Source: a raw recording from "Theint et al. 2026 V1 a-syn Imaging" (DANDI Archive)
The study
Lewy body dementias involve alpha-synuclein aggregates in cortical neurons and impaired visual perception. Thy1-jRGECO1a mice received alpha-synuclein pre-formed fibrils, which seed aggregates, or a control solution in primary visual cortex (V1), and were imaged awake through a cranial window over the following months. The file does not give this mouse's group.

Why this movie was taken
It is one of many recordings of spontaneous or visually evoked activity; here, gratings 4 months after injection. Upper layers of V1, head-fixed; depth not given. jRGECO1a brightens in neurons and their processes when they fire; it does not report aggregates. Left: fluorescence. Right: same field, rise above each pixel's 30th percentile, black 0% to white +80%; faint flickering grain is photon noise. By protocol, gratings in one of 8 directions were shown to the opposite eye for 1 s, with 3 s gray between; onsets and directions are not in the file. Clip 0 to 59.6 s, 150 frames 0.4 s apart, each averaging 4 raw frames (10 Hz), from the middle of a longer recording. Pixels 1.1 µm. Sideways motion was aligned; depth motion remains; bleaching uncorrected. The picture may be rotated or mirrored.

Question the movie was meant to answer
Which neurons and processes change brightness during grating presentation, when, and how strongly?

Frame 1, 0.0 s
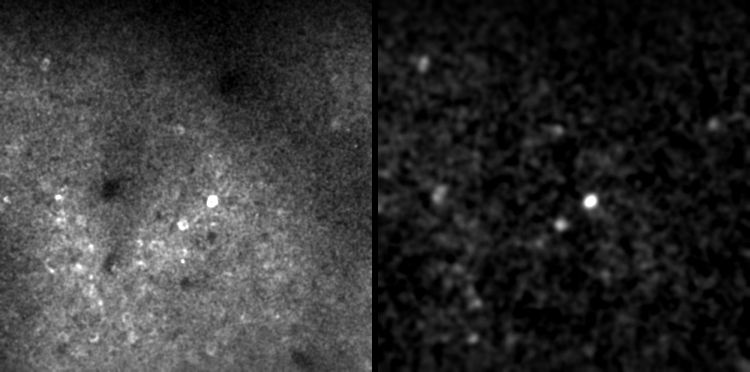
This is a patch of upper-layer visual cortex in an awake mouse, where excitatory neurons, the main cells labelled by Thy1 lines, sit in a dense felt of dendrites and axons (neuropil). Thalamic and local cortical inputs converge on each cell. In mouse V1 generally, many respond best to a particular grating orientation or direction, so any one grating should recruit only a sparse subset. Spikes open voltage-gated calcium channels, and the calcium brightens jRGECO1a quickly. The fade is quick too: in layer 2/3 of Thy1-jRGECO1a mice the signal halves in roughly 0.11 to 0.18 s after a visual response (PMC6181368), so a single burst can be largely cleared by the next 0.4 s frame. The gratings probe which cells are recruited and how reliably; with the group unknown, nothing here can be assigned to synuclein.

At this moment activity is sparse. One neuron is strongly active, its soma at or above the +80% ceiling, so it has probably just fired a burst. A close neighbour is moderately elevated and a few scattered cells weakly so, while the neuropil stays near baseline. Some somata look like rings, as expected for an indicator excluded from the nucleus. Several small spots are bright in raw fluorescence yet show little rise; these may be indicator accumulated in lysosomes, known for jRGECO1a, rather than firing. The dark patches and broad shadow are probably blood vessels. One frame cannot separate a visual response from spontaneous firing.

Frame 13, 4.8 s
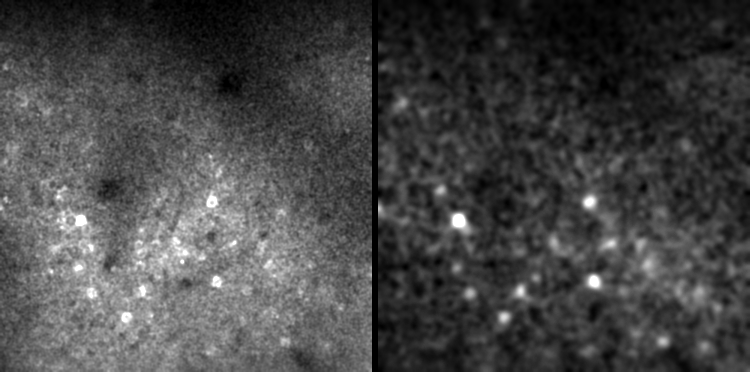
The local circuit alternates between joint events and lulls of a second or two. The neuron that was strongest at the start falls to about half of its level by 0.8 s, as calcium is cleared. By then a different cell, lying between it and its former partner, and a left-side neuron are active. At 1.2 s the first neuron returns to the ceiling together with its partner and the left-side neuron, and the neuropil brightens: a first joint event, in which cells that had declined fire again. By 1.6 s it is over. A few neurons fire at 2.4 s and, more strongly, at 3.2 s, including the first one again, and 4.0 s is another lull. At 4.4 s about seven somata are raised, with the left-side neuron at the ceiling, and by 4.8 s about twelve are, three at the ceiling, with the strongest neuropil brightening so far.

Neuropil pools calcium in many axons and dendrites, so its rise suggests shared input. A grating could supply it: the two joint events lie 3.2 to 3.6 s apart, close to the 4 s stimulus cycle, and the first neuron and the left-side neuron took part in both. An arousal change or spontaneous population event remains possible. The first neuron's firing at 3.2 s shows that its activity is not confined to one moment of the cycle.

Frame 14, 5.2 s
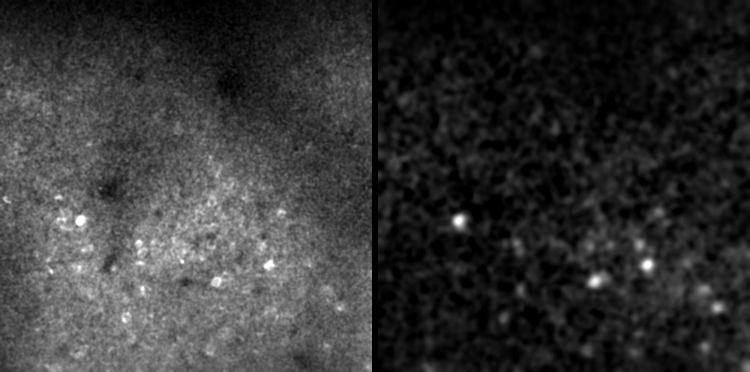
The joint event breaks up within 0.4 s. Two of the strongest neurons stay bright, which at this indicator's speed means they probably kept spiking. The third falls from the ceiling to near its surroundings, most of the weaker somata fade, and the neuropil rise collapses across the field. Meanwhile another neuron, already moderately raised in the bright neuropil at 4.8 s, becomes strong, and a few cells near it rise more weakly. Recruitment may therefore be staggered, as expected if cells receive the same drive through different synaptic routes.

The abrupt loss fits calcium clearance. In Thy1-jRGECO1a mice the signal halves in under 0.2 s (PMC6181368), so a cell that stops firing should lose most of its rise between two frames. In raw fluorescence rings vanish because somata that stop firing sink into the neuropil, whereas the small steady puncta stay as sharp as before, so a change of focal plane is not needed. The earlier broad rise, including its neuropil part, is therefore best read as real shared activity that ended.

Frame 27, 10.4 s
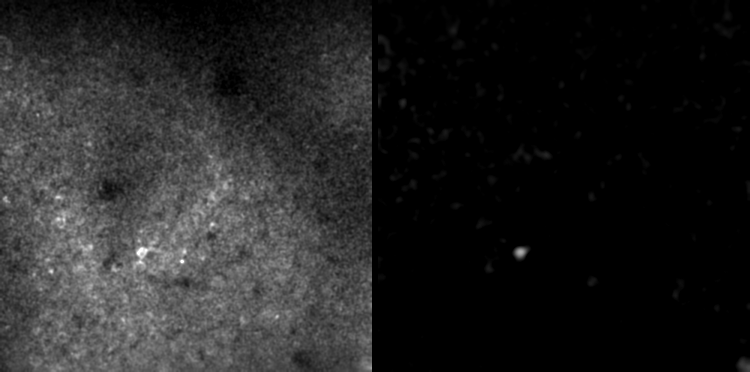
The local circuit returns to sparse, shifting recruitment after the joint event. All three neurons that were strong at 5.2 s are near baseline by 6.0 s, when one other cell is bright. The left-side neuron then climbs again, to more than half the ceiling at 7.2 s, and stays intermittently raised until 9.6 s, which points to renewed spiking rather than slow decay. Two new cells rise at 8.0 s, and several others at 8.4 and 8.8 s, including the 6.0 s neuron. About seven somata are raised at 8.4 s, one 4 s cycle after the rise at 4.4 s, but without its broad neuropil lift; a different grating direction could recruit other cells more weakly.

By 10.4 s the neuropil sinks below baseline and many rings disappear into it. Here baseline is each place's own low-activity level, not silence, so a lull in ongoing input to axons and dendrites can lower it. The small puncta stay sharp and at full brightness, which argues against a shift in depth or a loss of light. One soma stands out, quiet at 9.6 s but already active at 6.4 s, so it has probably fired again.

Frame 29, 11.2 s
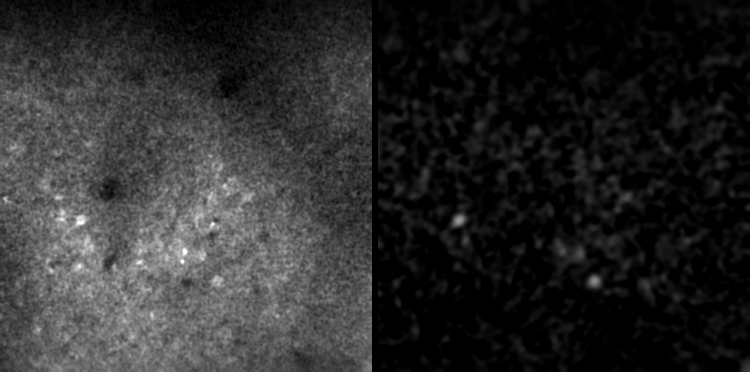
Activity passes from one neuron to a different small set as the neuropil recovers from a lull. The neuron that stood out at 10.4 s drops to a faint rise by 10.8 s and is gone at 11.2 s, a pace that calcium clearance after a brief burst explains. At 10.8 s the neuropil sinks further below baseline, while the small bright puncta hold their contrast, so the dip is probably a low point in the calcium of axons and dendrites rather than a loss of focus.

By 11.2 s the neuropil is back near baseline across the whole field, so ongoing input has probably resumed. Two somata go well beyond it, to roughly half the +80% ceiling, and a close pair between them rises weakly. The two strong cells have probably fired; both were among the strongest at 4.8 s. Whether this belongs to a grating response cannot be judged, because onsets are unknown and a response may come at onset or offset.

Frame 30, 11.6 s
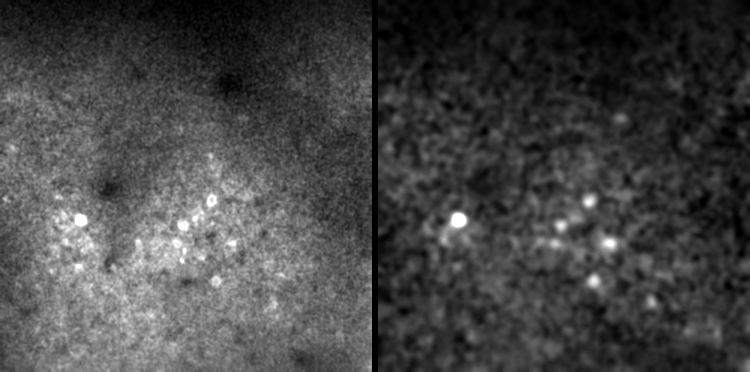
Activity grows into another joint event, about as strong as the one at 4.8 s. The left-hand neuron of the two active at 11.2 s climbs from roughly half the +80% ceiling to the ceiling, and the other brightens too. That continued climb suggests further spiking is adding calcium faster than it is cleared. Three more somata become strong, including both members of the central pair seen at 0.0 and 1.2 s, and a few rise weakly, while the neuropil lifts across much of the field, probably reflecting shared synaptic drive or a brief arousal change. One newly strong soma is a sharp ring, so its signal is cytoplasmic as expected.

The steady puncta are as sharp as in the frames before, so the newcomers are better explained by firing than by a shift of focus.

This event falls 6.8 s after the one at 4.8 s, which is not a whole number of 4 s cycles. That does not exclude visual drive: single-frame peaks are coarse, gratings differ in direction, and responses at onset and offset are 1 s apart. A spontaneous event remains equally possible.

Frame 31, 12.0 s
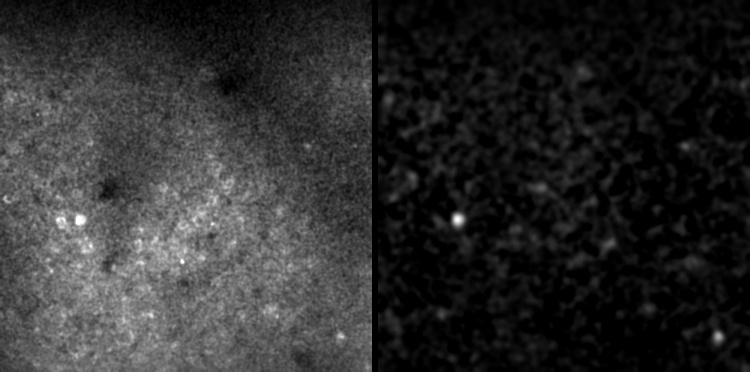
The joint event collapses within 0.4 s, leaving one neuron clearly active. The neuron that reached the ceiling at 11.6 s stays bright but dims, so it probably fired longer than the others; clipping hides its true peak. The other strong somata drop to near baseline, and the neuropil rise disappears. Far from this group, near the lower right edge, a different soma rises moderately, probably from fresh firing.

Such a loss is what calcium clearance predicts once spiking stops, since the signal in Thy1-jRGECO1a mice halves in under 0.2 s (PMC6181368). In raw fluorescence the sharp ring of 11.6 s sinks back into the neuropil, while a ring-shaped soma beside the persistent neuron remains visible with almost no rise, as expected if it is near its usual brightness. The small steady puncta keep their contrast, so no depth shift is needed. The persistent neuron, raised for three consecutive frames, shows the most prolonged firing here.

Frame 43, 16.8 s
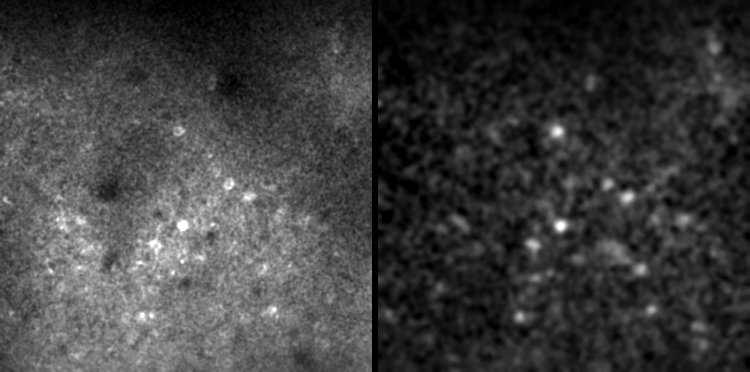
The circuit goes from a near-silent stretch into another joint event, the first since 11.6 s. The persistent neuron is back at baseline by 12.8 s, so its calcium has cleared. Only weak, isolated rises follow until 16.0 s. By 16.8 s about eight somata are raised, three of them strongly and one at the ceiling, with a clear neuropil lift. They probably fired together on shared input. Several are crisp rings in raw fluorescence, as expected when calcium rises in cytoplasm around a dark nucleus.

Between these events the field falls below baseline twice, near 12.8 and 15.2 s, recovering at 13.6 s. The small bright puncta keep both their sharpness and their brightness while the neuropil around them dims, which a loss of collected light or of focus would not do. The dips therefore probably reflect real lulls in the calcium of axons and dendrites.

This event comes 12 s after the one at 4.8 s, three stimulus cycles, which is consistent with visual drive but, from so few events, does not establish it.

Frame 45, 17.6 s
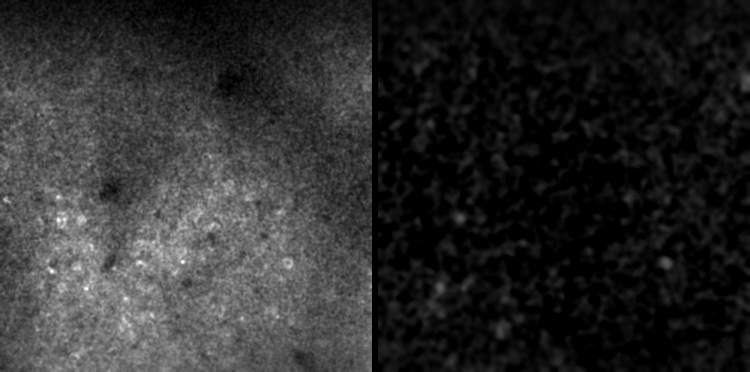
The joint event breaks up in two steps, and one neuron outlasts the rest. By 17.2 s the cell that was at the ceiling falls to about half and most other raised somata drop to faint remnants, with the neuropil lift lost. One neuron to their right instead climbs from strong to near the ceiling. Its rise against the falling background suggests continued spiking, or a later burst, added calcium while its neighbours were already declining.

At 17.6 s that neuron also disappears. If its spiking stopped, clearance alone could do this, because the signal halves in under 0.2 s in Thy1-jRGECO1a mice (PMC6181368) and each frame spans 0.4 s. Its soma is no longer distinguishable in raw fluorescence, while a different ring-shaped soma appears with only a modest rise. Several small puncta stay sharp throughout, so a depth shift is unlikely and the circuit probably has gone quiet.

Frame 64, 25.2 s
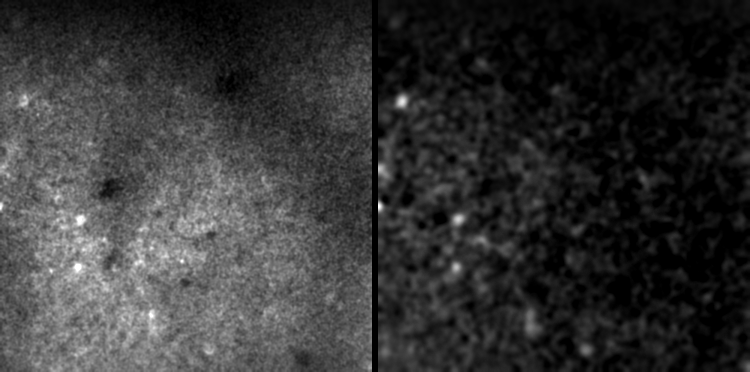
The circuit passes from sparse, one-at-a-time firing, through one brief burst, into a partial group event on one side of the field. A ring-shaped soma is moderately raised at 18.8 s although the surrounding neuropil lies below baseline, others rise at 20.4, 21.6 and 22.8 s. At 23.2 s the neuron that was strongest at the start of the movie reaches the ceiling, with a few weak companions and a neuropil lift, and it has lost about half of that by 23.6 s. This turnover fits sparse recruitment.

A neuron near the central dark patch is raised from 23.6 to 24.0 s, wanes by 24.8 s and is stronger again at 25.2 s, so it has probably fired again. By then a second soma below it, one toward the upper left and signals at the left margin have joined, with neuropil raised mainly on that side.

From 24.0 s the steady puncta lose about a fifth of their contrast, and the paired ring-like structure beside that neuron has vanished, with its place below baseline. A real depth shift, perhaps a tilt, therefore probably shapes this one-sided pattern, and visual drive remains unproven.

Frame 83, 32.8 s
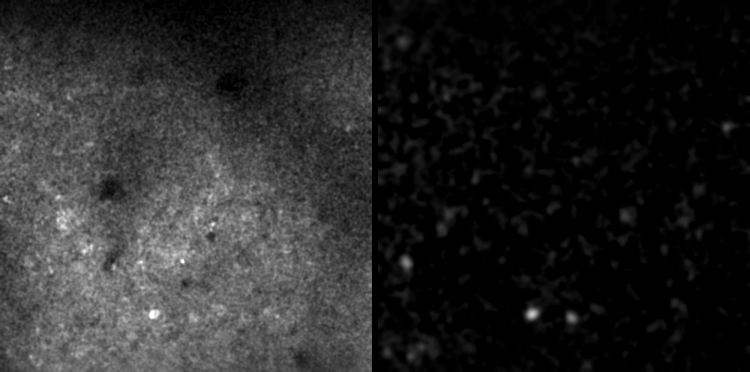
The circuit hands activity from one group of cells to another while the tissue is displaced, then settles into sparse firing. At 26.0 s the steady puncta lose about 40% of their contrast, the clearest sign of a depth shift so far, as a new lower-left soma becomes strong. At 26.4 s the neuron near the central dark patch is at the ceiling and a ring-shaped soma to its right joins it. The ring fades by 26.8 s and the neuron by 27.6 s, when other somata are raised, mostly in the lower field. Refocusing may contribute to this exchange until the puncta recover at 27.6 s.

The neuropil falls below baseline at 28.8 s, but left-margin somata stay visible. At 29.6 to 30.0 s several scattered neurons rise together, one in the lower field nearly to the ceiling, another at the left margin and one near the upper vessel. By 30.4 s most of this is lost and the neuropil has sunk below baseline again, with puncta sharp, so the group has probably stopped firing. The lower neuron then rises at 31.6 s, fades at 32.0 s and is strong again at 32.8 s, when a neighbour joins it. This stop-and-start signal suggests separate short bursts.

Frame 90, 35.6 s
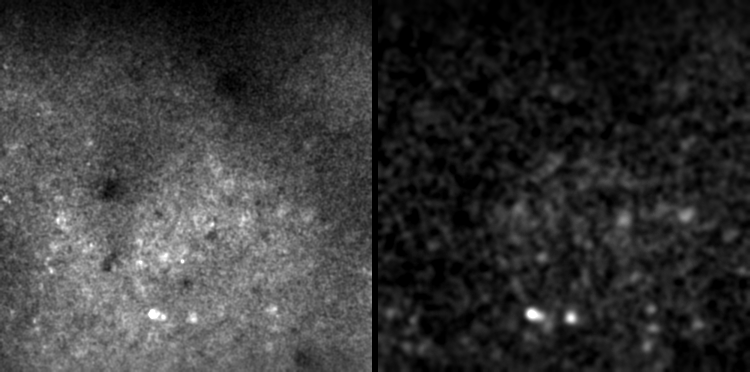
The lower neuron winds down over about 2 s and then fires again, this time joined by its neighbour. From 32.8 to 33.6 s its signal falls in steps while the surrounding neuropil recovers, so a general dimming cannot explain it. The fall is much slower than jRGECO1a's own decay in Thy1 mice, which halves in under 0.2 s (PMC6181368), so the cell was probably still spiking at a falling rate. It is faint or lost at 34.8 s, strong at 35.2 s and at the ceiling by 35.6 s, probably from a fresh burst. An adjoining lobe also brightens, perhaps a touching cell or a process.

The neighbour, weak after 32.8 s, becomes bright only at 35.6 s. The pair were also active together at 32.8 s, and focus is steady through this stretch, so they may share input. Elsewhere a lower-right cluster rises at 33.2 s and fades by 34.4 s, and a left-margin neuron is strong at 33.6 and 34.0 s. The pair's 2.8 s spacing is shorter than the stimulus cycle, so at least part of its firing is not locked to one moment of that cycle.

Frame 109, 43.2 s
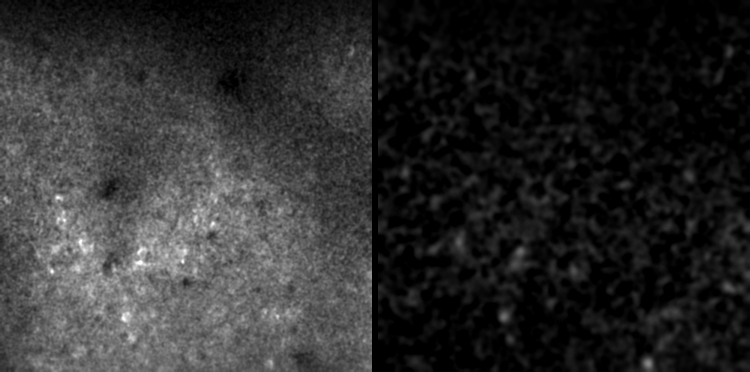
Two joint events pass through the field before it goes quiet. At 36.0 and 36.4 s about nine somata are raised: the lower neuron stays near the ceiling beside its neighbour, a ring-shaped cell to their left joins, and a neuron right of centre reaches the ceiling, with the neuropil rising by 36.4 s. By 36.8 s the lower neuron has only a weak rise and the event is fading.

The right-of-centre neuron rises again at 38.0 s beside a companion. At 38.8 s it leads the widest recruitment so far, about thirteen somata with a neuropil lift, including the lower neuron, the ring-shaped cell and a left-side neuron that peaks at 39.2 s. The leader holds the ceiling for 0.8 s, longer than clearance after one burst would allow, so it probably kept spiking. It falls by 40.4 s and is at the ceiling again at 40.8 s, a separate burst. The left-side neuron is lost by 40.0 s, when a left-margin cell flares instead.

By 42.0 s the leader is weak and a different left-side cell stands out. At 43.2 s the neuropil is near baseline and only faint rises remain. The steady puncta are sharp throughout, so these changes are mainly firing and clearance.

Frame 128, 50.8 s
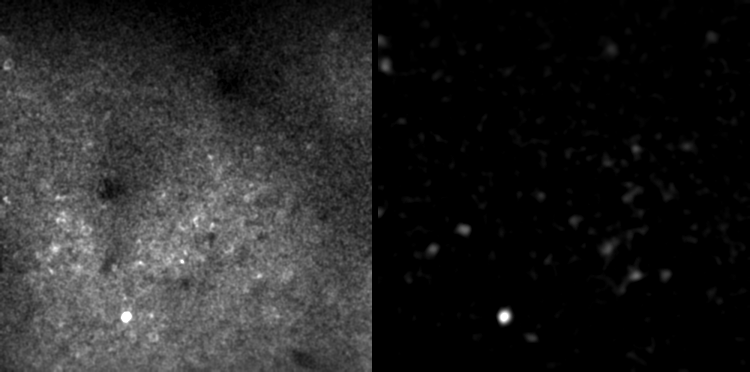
The circuit moves through two modest group events into prolonged firing of a single cell. A left-side soma reaches the ceiling at 43.6 s while the neuropil lifts. At 44.8 s about seven somata, mostly on the left, rise with a broad neuropil brightening, just after a brief softening of the puncta at 44.4 s, so slight motion may contribute. A lull near 46.8 s takes the neuropil below baseline.

At 47.2 s a modest group appears in the lower left, and by 47.6 s the neuropil is raised again. A neuron right of centre climbs in steps from 47.6 s to the ceiling at 48.4 s, declines by 49.2 s and is lost by 49.6 s, so calcium was being added for almost a second. Other somata come and go meanwhile, with puncta sharp, which suggests changing recruitment rather than a plane shift.

At 50.4 s a lower-left soma reaches the ceiling and it is still there at 50.8 s, while the neuropil falls well below baseline. It is probably the ring-shaped cell left of the lower pair, which had been moderately raised at 43.6 and 49.2 s, so this is a fresh and much larger burst. Its firing during a neuropil lull suggests drive that its neighbours do not share.

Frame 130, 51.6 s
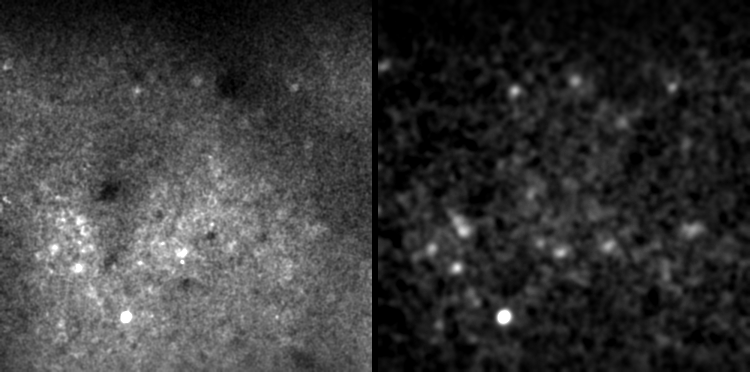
The circuit widens from one strongly active neuron into another joint event. The lower-left neuron, at the ceiling at 50.8 s, drops to a moderate rise at 51.2 s and is back at the ceiling at 51.6 s. With a signal that halves in under 0.2 s in these mice (PMC6181368), a short pause in spiking followed by a fresh burst explains this. The small puncta stay sharp at 51.2 s, so a plane shift is not needed.

By 51.6 s about ten other somata are raised and the neuropil lifts broadly, which suggests shared input or a change in arousal. Several of these, including two left-side cells, were already weakly raised at 50.8 s despite the neuropil lull then, so recruitment had begun before the field as a whole recovered.

The event falls ten 4 s cycles after the one at 11.6 s, which is consistent with visual drive, but one such match could be chance and cannot establish grating onset.

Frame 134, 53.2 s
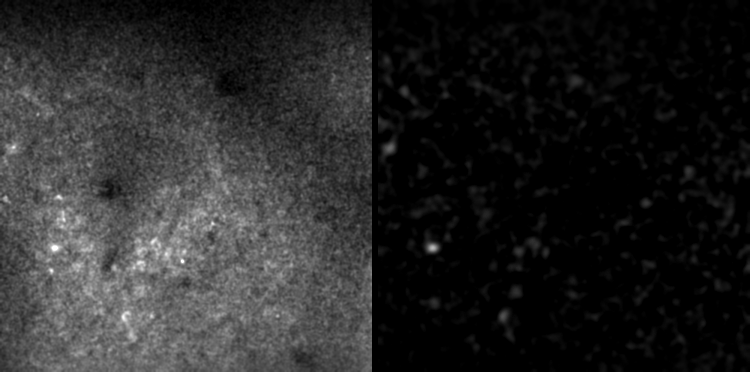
The joint event decays while one neuron stays strongly active and a few others take over. By 52.0 s most companions of the lower-left neuron and much of the neuropil rise have faded, yet that cell holds the ceiling through 52.4 s and dims only slightly by 52.8 s. Its calcium has stayed high since 50.4 s apart from one dip, far longer than the indicator takes to decay, so it has probably spiked repeatedly. At 52.4 s a left-side soma climbs sharply to the ceiling, two cells appear just below the lower-left neuron, and a central cluster begins a rise that strengthens at 52.8 s. This suggests staggered recruitment, with the small puncta steady.

By 53.2 s the neuropil falls below baseline and the left-side soma, itself declining, is the only strong cell. The lower-left neuron leaves a faint arc with a thin tail, probably its cytoplasmic rim and a process at low calcium. Losing the rest within 0.4 s is what clearance predicts once firing stops. The cluster's rise, spread over two frames, cannot be tied to a grating without known onsets.

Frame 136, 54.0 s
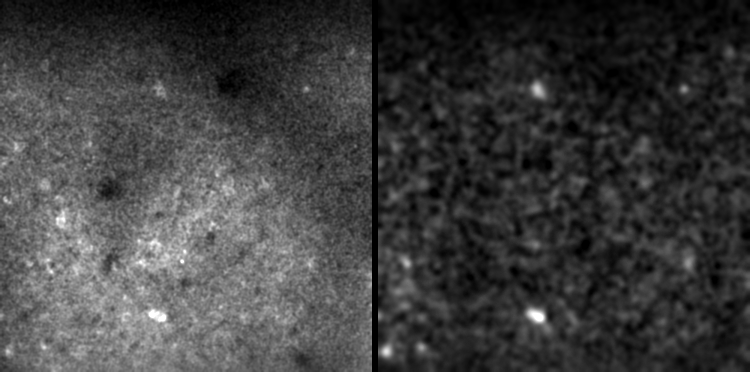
The circuit passes from the left-side soma to a fresh joint event led by a burst lower in the field. The left-side soma is only faintly raised by 53.6 s, the end of a stepwise decline since 52.4 s that suggests its spiking tailed off. The neuropil has then recovered from its dip, and a few somata rise, including one at the upper right that fades by 54.0 s.

At 54.0 s the neuropil brightens across most of the field, one of the strongest lifts so far, and a two-lobed soma reaches the ceiling, probably the lower neuron and adjoining lobe active at 35.6 s. A small ring was already visible near its place at 53.6 s with little rise, and the steady puncta are unchanged, so new spiking is the likely cause. Both lobes rise equally this time, consistent with two touching cells firing together or one cell and its process. The ring just left of it, probably the lower-left neuron, is visible but hardly raised, so these neighbours need not fire together. Other rises, one near the upper vessel and others at the lower-left edge, are far apart. The broad neuropil lift suggests shared input or arousal recruiting only a sparse set of somata.

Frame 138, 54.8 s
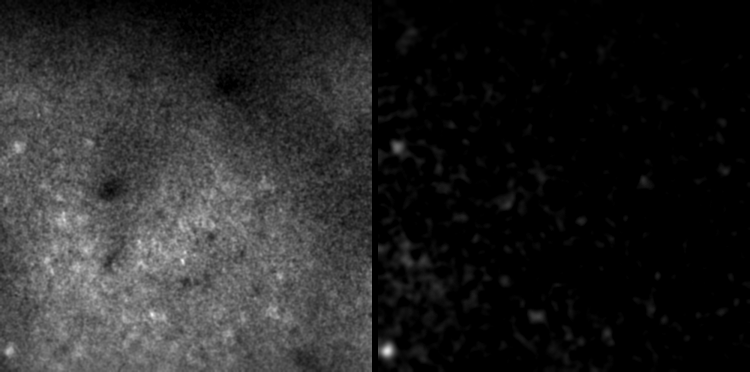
The circuit passes from the two-lobed soma's burst to a cell at the lower-left corner, while the tissue shifts in depth. The two-lobed soma stays strong at 54.4 s, slightly dimmer, so spiking probably tapered rather than stopped. By 54.8 s it is only a faint patch; clearance could account for this, but the small steady puncta lose about a third of their contrast in the same frame, and many rings blur. The neuropil falls below baseline, more on the right, so a tilted plane shift probably hides some activity.

The corner neuron, already strong at 54.0 s, peaks near the ceiling at 54.4 s and dims only a little at 54.8 s despite the general fall. It has probably kept spiking, though its broader outline in raw fluorescence suggests refocusing may contribute. A left-margin soma and one right of centre appear at 54.4 s; the first fades only partly, the second almost completely. This staggered recruitment gives no clear stimulus-locked response.

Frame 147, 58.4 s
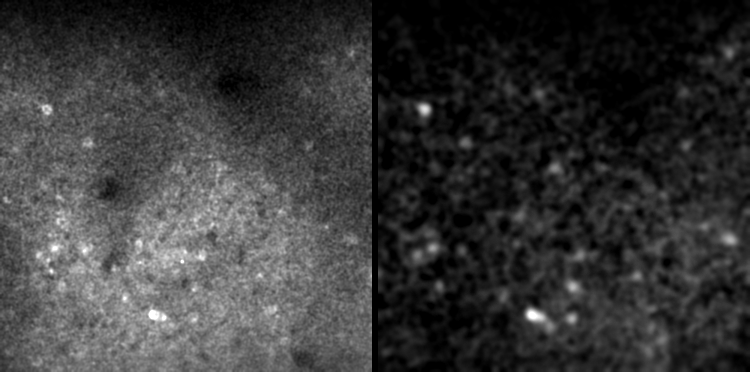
The circuit passes through an apparently quiet stretch into another joint event. By 55.2 s the corner neuron keeps only a weak rise, while a small cluster to its upper right rises moderately and is lost by 56.0 s. The neuropil is then mostly below baseline, and the puncta stay soft until about 56.4 s, so a displaced field could hide some firing. At 57.2 s only a few well-separated somata rise, before the neuropil recovers at 57.6 s.

By 58.4 s the two-lobed soma is at the ceiling, an upper-left ring is strong, and many cells rise weakly with the neuropil, suggesting shared input or arousal. The two-lobed soma was visible at 57.2 and 57.6 s with far less rise, so a fresh burst is likely. The puncta have by then recovered and change little as the upper-left ring appears, so that cell has probably fired too, although slight refocusing cannot be excluded.

Its bursts at 54.0 and 58.4 s are roughly one stimulus cycle apart, but one repeat cannot establish visual locking.

